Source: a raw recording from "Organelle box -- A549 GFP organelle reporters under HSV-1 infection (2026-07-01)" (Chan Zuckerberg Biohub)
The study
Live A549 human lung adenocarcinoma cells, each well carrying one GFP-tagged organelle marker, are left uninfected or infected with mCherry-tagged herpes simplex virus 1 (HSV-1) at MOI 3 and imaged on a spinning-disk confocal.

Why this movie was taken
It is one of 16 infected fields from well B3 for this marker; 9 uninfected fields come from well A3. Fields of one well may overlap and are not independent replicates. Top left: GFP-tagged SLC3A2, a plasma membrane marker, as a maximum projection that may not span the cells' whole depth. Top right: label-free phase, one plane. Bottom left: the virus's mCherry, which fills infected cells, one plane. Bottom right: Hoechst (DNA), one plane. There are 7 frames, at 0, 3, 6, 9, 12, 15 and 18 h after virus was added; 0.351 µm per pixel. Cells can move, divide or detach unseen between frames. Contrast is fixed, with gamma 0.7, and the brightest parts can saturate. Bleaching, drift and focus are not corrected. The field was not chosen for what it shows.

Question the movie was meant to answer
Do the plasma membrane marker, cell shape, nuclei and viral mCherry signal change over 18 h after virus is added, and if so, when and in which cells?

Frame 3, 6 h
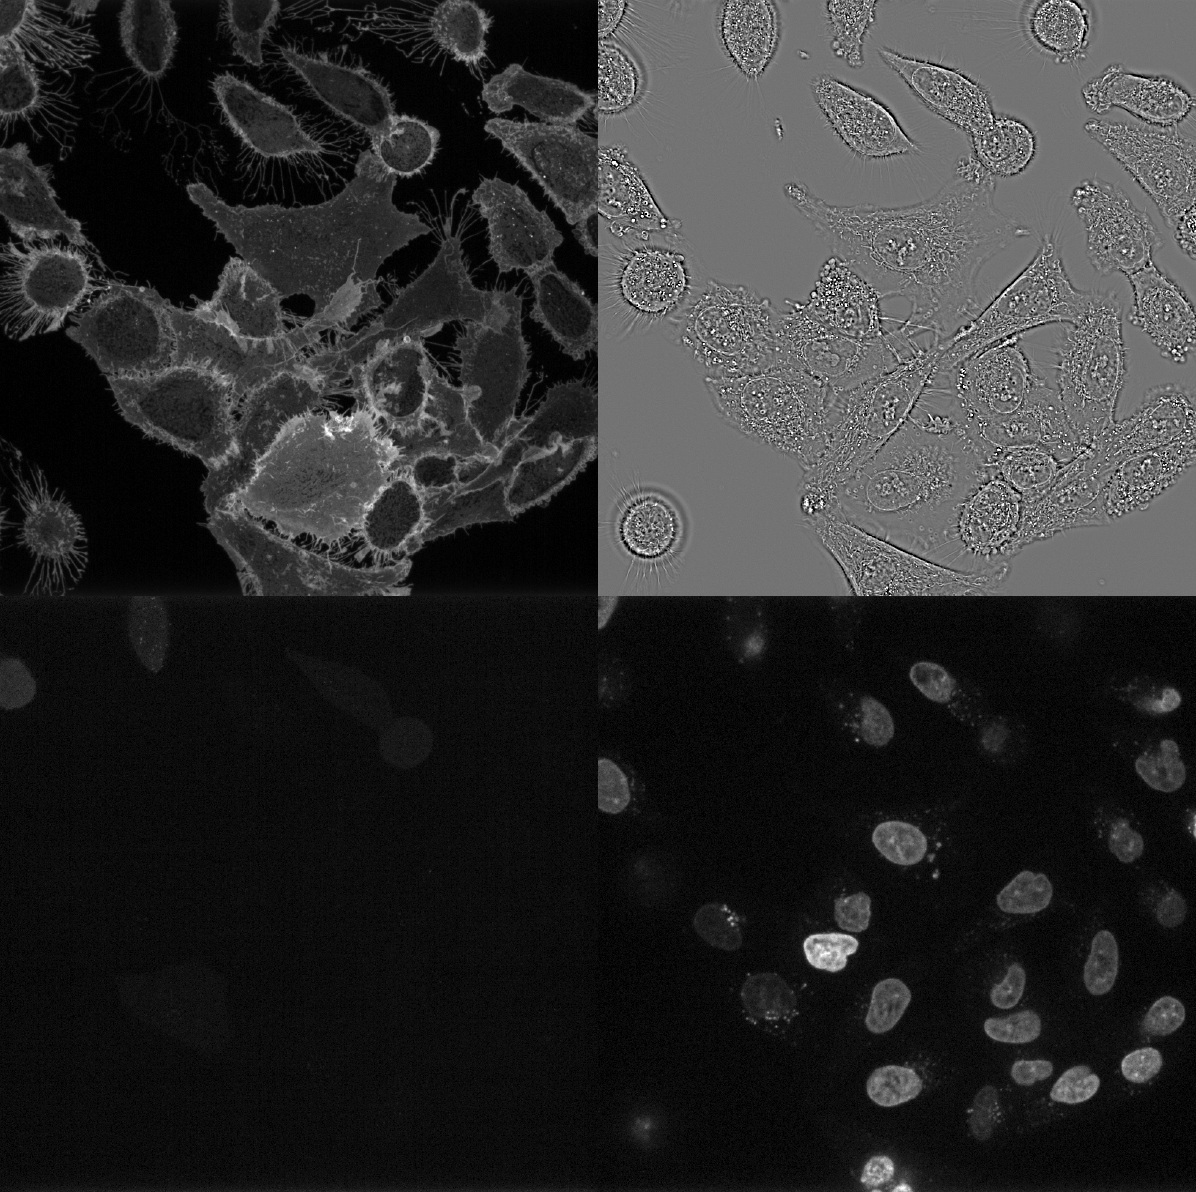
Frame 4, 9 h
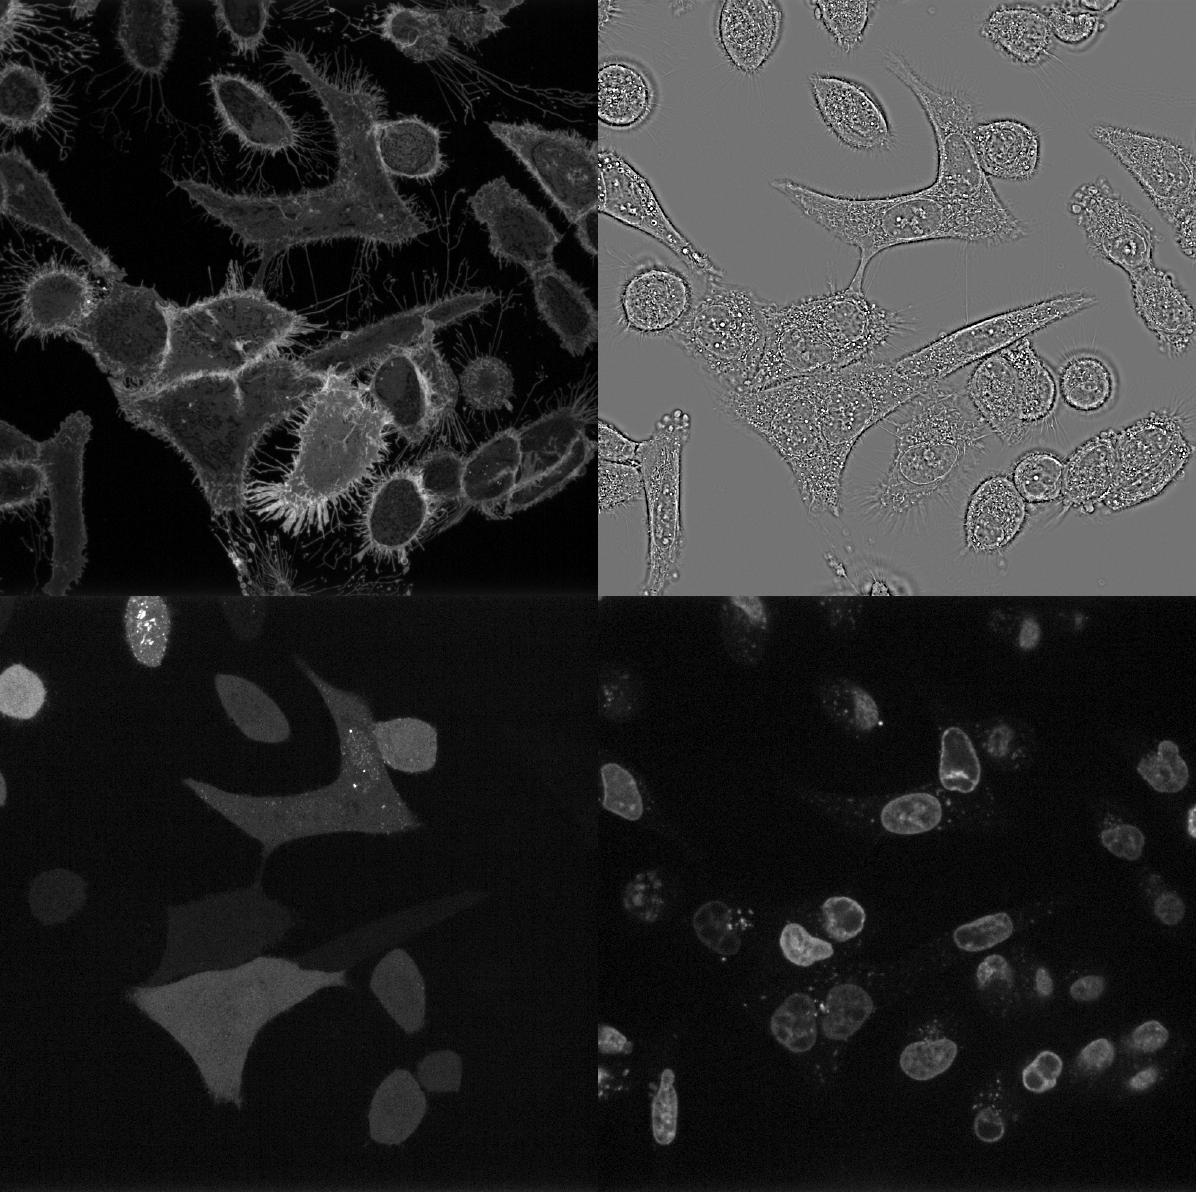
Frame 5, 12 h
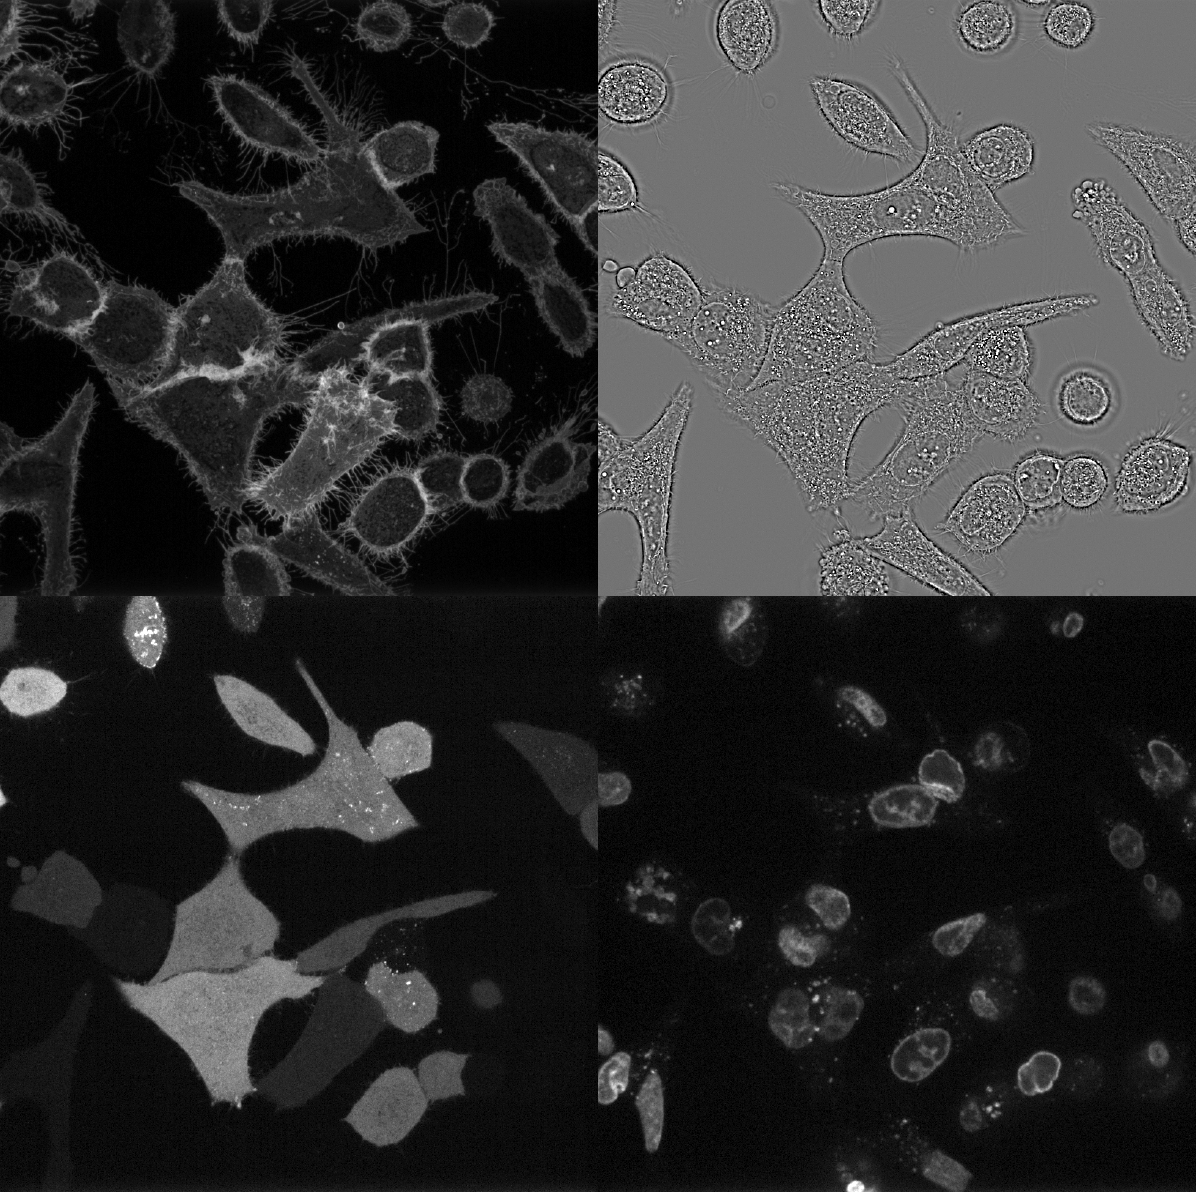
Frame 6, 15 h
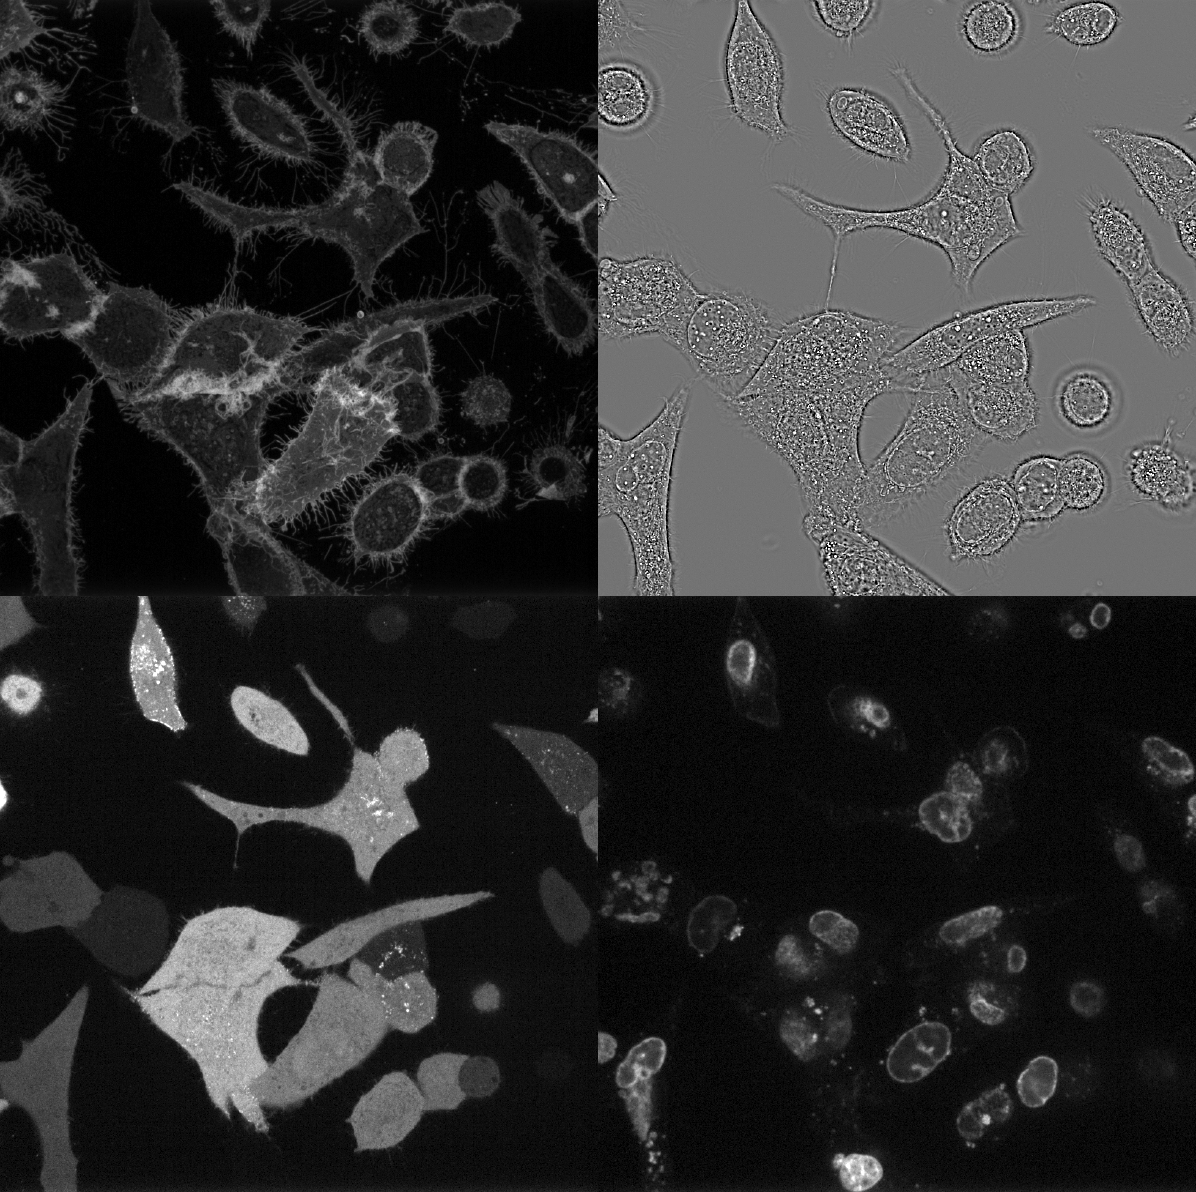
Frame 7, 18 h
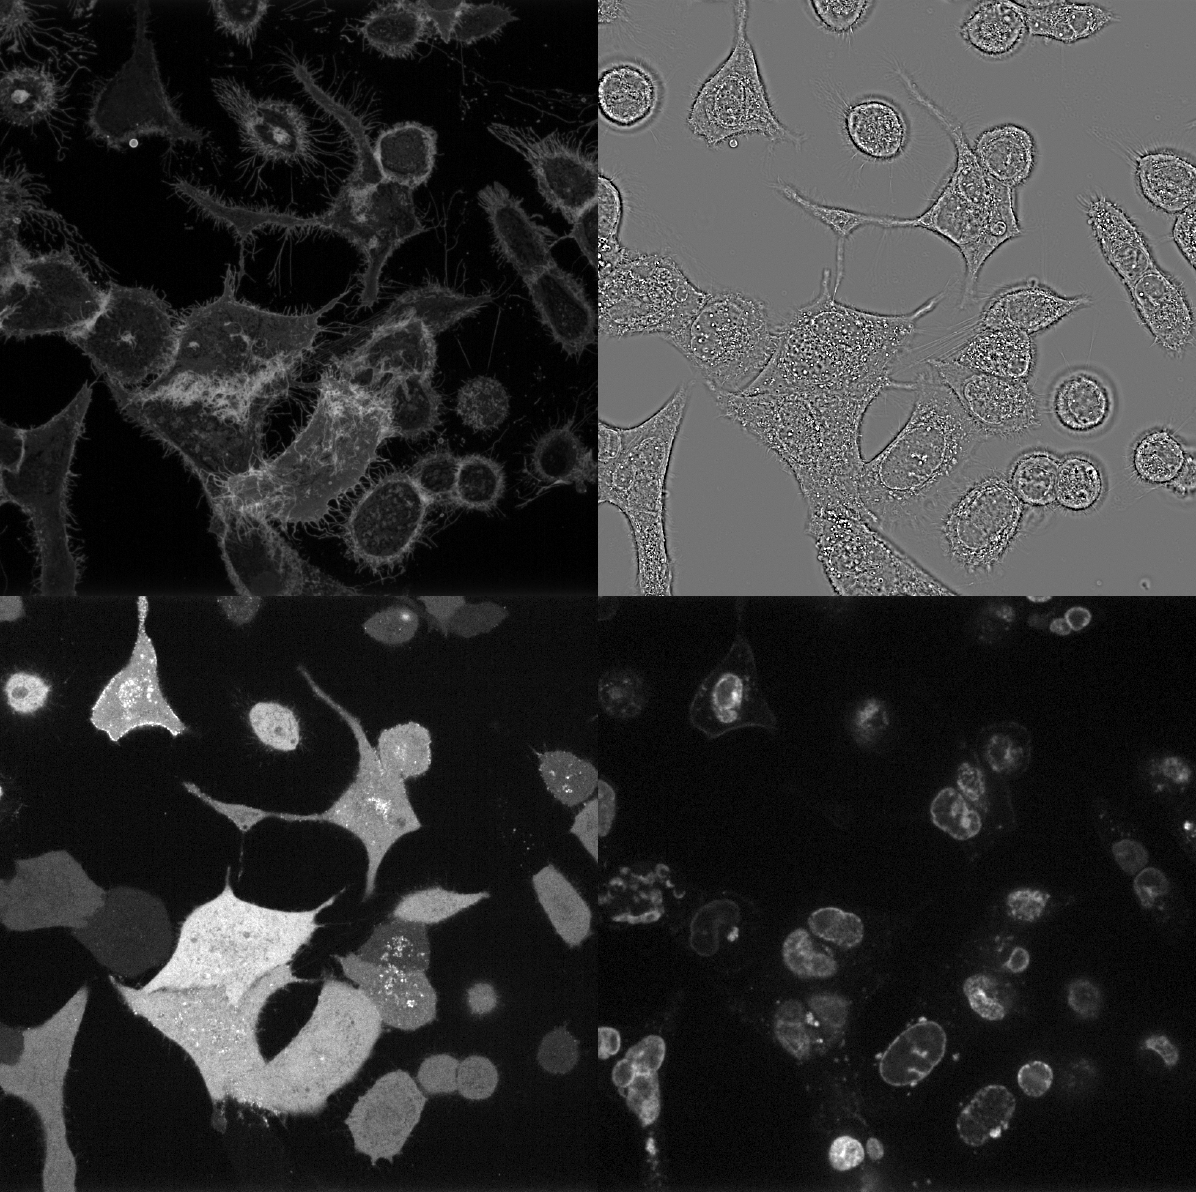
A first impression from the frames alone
Strongly infected neighbours stay separate for hours while a less advanced neighbour is fused. Seen: the two large cells touch from 9 to 18 h with a dark seam and SLC3A2-rich band even after their mCherry matches. The rounded partner, positive at 6 h, also stays distinct from the fused pair. Meanwhile the early elongated cell joined a dark neighbour by 9 h, and the lower island cell joined the late SLC3A2-rich cell by 18 h. Established: gD-expressing cells can become poor targets through receptor interference. Inference: fusion may favour pairs of unequal infection stage. Against this, the upper cell was dim at 9 h yet did not fuse, and the field-edge pair apparently fused when both had been dark. Contact geometry or junctions could decide instead.

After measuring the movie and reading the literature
Most touching herpes-infected cells stay separate
Two neighbouring herpes-infected lung cells kept separate contents for nine hours, but so did nearly every contact I picked out from 9 h on, whether or not the partners' viral signal matched, so the idea that fusion favours partners at different infection stages is not supported.

What the claim needs most could not be done: a blind list of every contact, and gD and nectin-1 staining. The test that could be run, fusion against difference in viral signal on hand-chosen contacts, did not support a preference for unequal partners.

The central sighting is real. The upper and lower cells touch from 9 to 18 h with an SLC3A2 ridge between them. Their mCherry runs 36/150, 286/410, 541/563 and 770/585: the upper cell begins dimmer, matches at 15 h and ends brighter, across a border that never disappears. Freely shared cytoplasm could not do this, so the seam is not a fold, and a maximum projection cannot make it because mCherry is a single plane. The round partner is clearly separate at 9-12 h, but by 18 h its mCherry matches with no dip and only its SLC3A2 ring argues for separation. The elongated cell very probably joined a dark neighbour by 9 h. The late joining of the lower and SLC3A2-rich cells is probable, not proved, because SLC3A2 had not evened out.

The first reader missed two things. The upper and lower bodies each seem to be syncytia made between 6 and 9 h, the upper from two mCherry-dark cells. And a cell about eleven times dimmer beside the upper body stayed distinct through 18 h.

Across 23 chosen contacts in four fields of one well, 32 of 33 unequal intervals stayed separate and one was a candidate fusion; of 14 near-equal intervals 12 stayed separate and two were unresolved. One candidate cannot measure a preference, intervals from one contact are not independent, and choosing visible borders favours non-fusion. The count shows only that unequal stage is not sufficient, from 9 h on, among these contacts. Bright SLC3A2 seams are ordinary in uninfected cells.

Early merging is suggestive: three probable events here and one in B_3_11 fell between 6 and 9 h. Two joined cells that were both dark, which counts against stage difference, though mCherry does not measure gD. Early contacts that did not fuse were not counted, and the cause is untested.

The record has no paper. The nearest paper opened, PMC5962101, already says that HSV-1 fusion is rare, that a gB syncytial mutant prefers uninfected neighbours, and that nectin-1 is lost from infected cells; PMC10950026 times that loss to 8 h in keratinocytes. What is left is a set of live examples. A decision needs faster imaging, all 16 fields scored blind from 6 h, and gD and nectin-1 staining.

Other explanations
1. gD receptor interference makes advanced pairs poor partners. For: nectin-1 is lost from infected keratinocytes by 8 h through new gD (PMC10950026); early merging involves a dark partner. Against: strongly unequal pairs stay apart 3-9 h (dim left/upper 11-fold; B_3_11 bright/dim 40-fold at 12 h; B_3_0 'd' 5-7-fold). All cells received virus together, so dark cells may already express gD. Untested. About 0.2.
2. Contact geometry or junction state decides. Nothing tested; no junction marker. About 0.3 as a contributor.
3. Seam is a fold or overlap in one cytoplasm. Against: crossing, inverted mCherry. About 0.03 for upper/lower.
4. The late candidate fusion is independent catch-up of mCherry. For: SLC3A2 uneven; mCherry rises everywhere. Against: step falls to control range. About 0.35. If so, unequal count is 0 fused of 33.
5. The round partner fused by a narrow neck at 15-18 h. For: mCherry equalised, no dip. Against: SLC3A2 ring. About 0.35. If so, near-equal fusion does occur, against the first reader's inference.
6. Early 'fusions' are overlap or unseen movement in 3 h gaps. For: no frames between. Against: two nuclei in one mCherry body afterwards. About 0.2 per event.

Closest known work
NEAREST: PMC5962101 (opened passages): HSV-1 fusion and PTP1B. States that cell fusion rarely occurs in HSV-1 infection, that a gB syncytial mutant prefers to fuse with adjacent uninfected cells so baseline fusion is higher at lower MOI, and that nectin-1 is downregulated in infected cells so it remains only on the adjoining uninfected cell. Same: rare fusion and the proposed principle. Differs: Vero cells and population scoring, not live contacts staged by mCherry in A549. Left as new: only live examples of named A549 contacts staying separate while their viral signal crosses; no new principle.
PMC10950026 (opened passages): new gD removes surface nectin-1 by 8 h; superinfection excluded by 6 h in keratinocytes. Differs: virion entry, not cell fusion.
PMC4810564 (opened passages): gD-independent superinfection exclusion by 2 h. Differs: entry, not cell fusion.
PMC9241892, PMC8472851, PMC13556964 (not opened; search hits): superinfection exclusion, fusion glycoproteins, syncytium-forming HSV-1.

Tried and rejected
Fold in one cytoplasm: rejected by the crossing step. Saturation hiding a seam: under 0.07% of mCherry pixels in the frames checked. SLC3A2-bright seam as a sign of blocked fusion: rejected, uninfected neighbours show it. Projection: SLC3A2 is a maximum projection, so a ridge alone can come from overlap; in-cell controls gave crests up to 3.3. mCherry is one plane, so a join above or below it would be missed, but could not leave a lasting step. Averaging: 9 px-wide medians could hide a narrow neck. B_3_11 upper lobe as a fusion at 12 h: not accepted, may be re-spreading. My first tally called 0 of 14 near-equal intervals 'not fused'; by ratio only 7 were resolved, and the dip test added 5. BR1 dips may partly reflect a narrow contact. Unusable: 9 h elongated-cell lines cross background; L/rich line at 12 h in a check partly on background; in-lower control at 9 h has a 0.22 step; in-upper control at 18 h 0.20, so steps near 0.2 are not proof; other3 'c' at 9 h and 'strip' at 12 h mis-sited (left out).

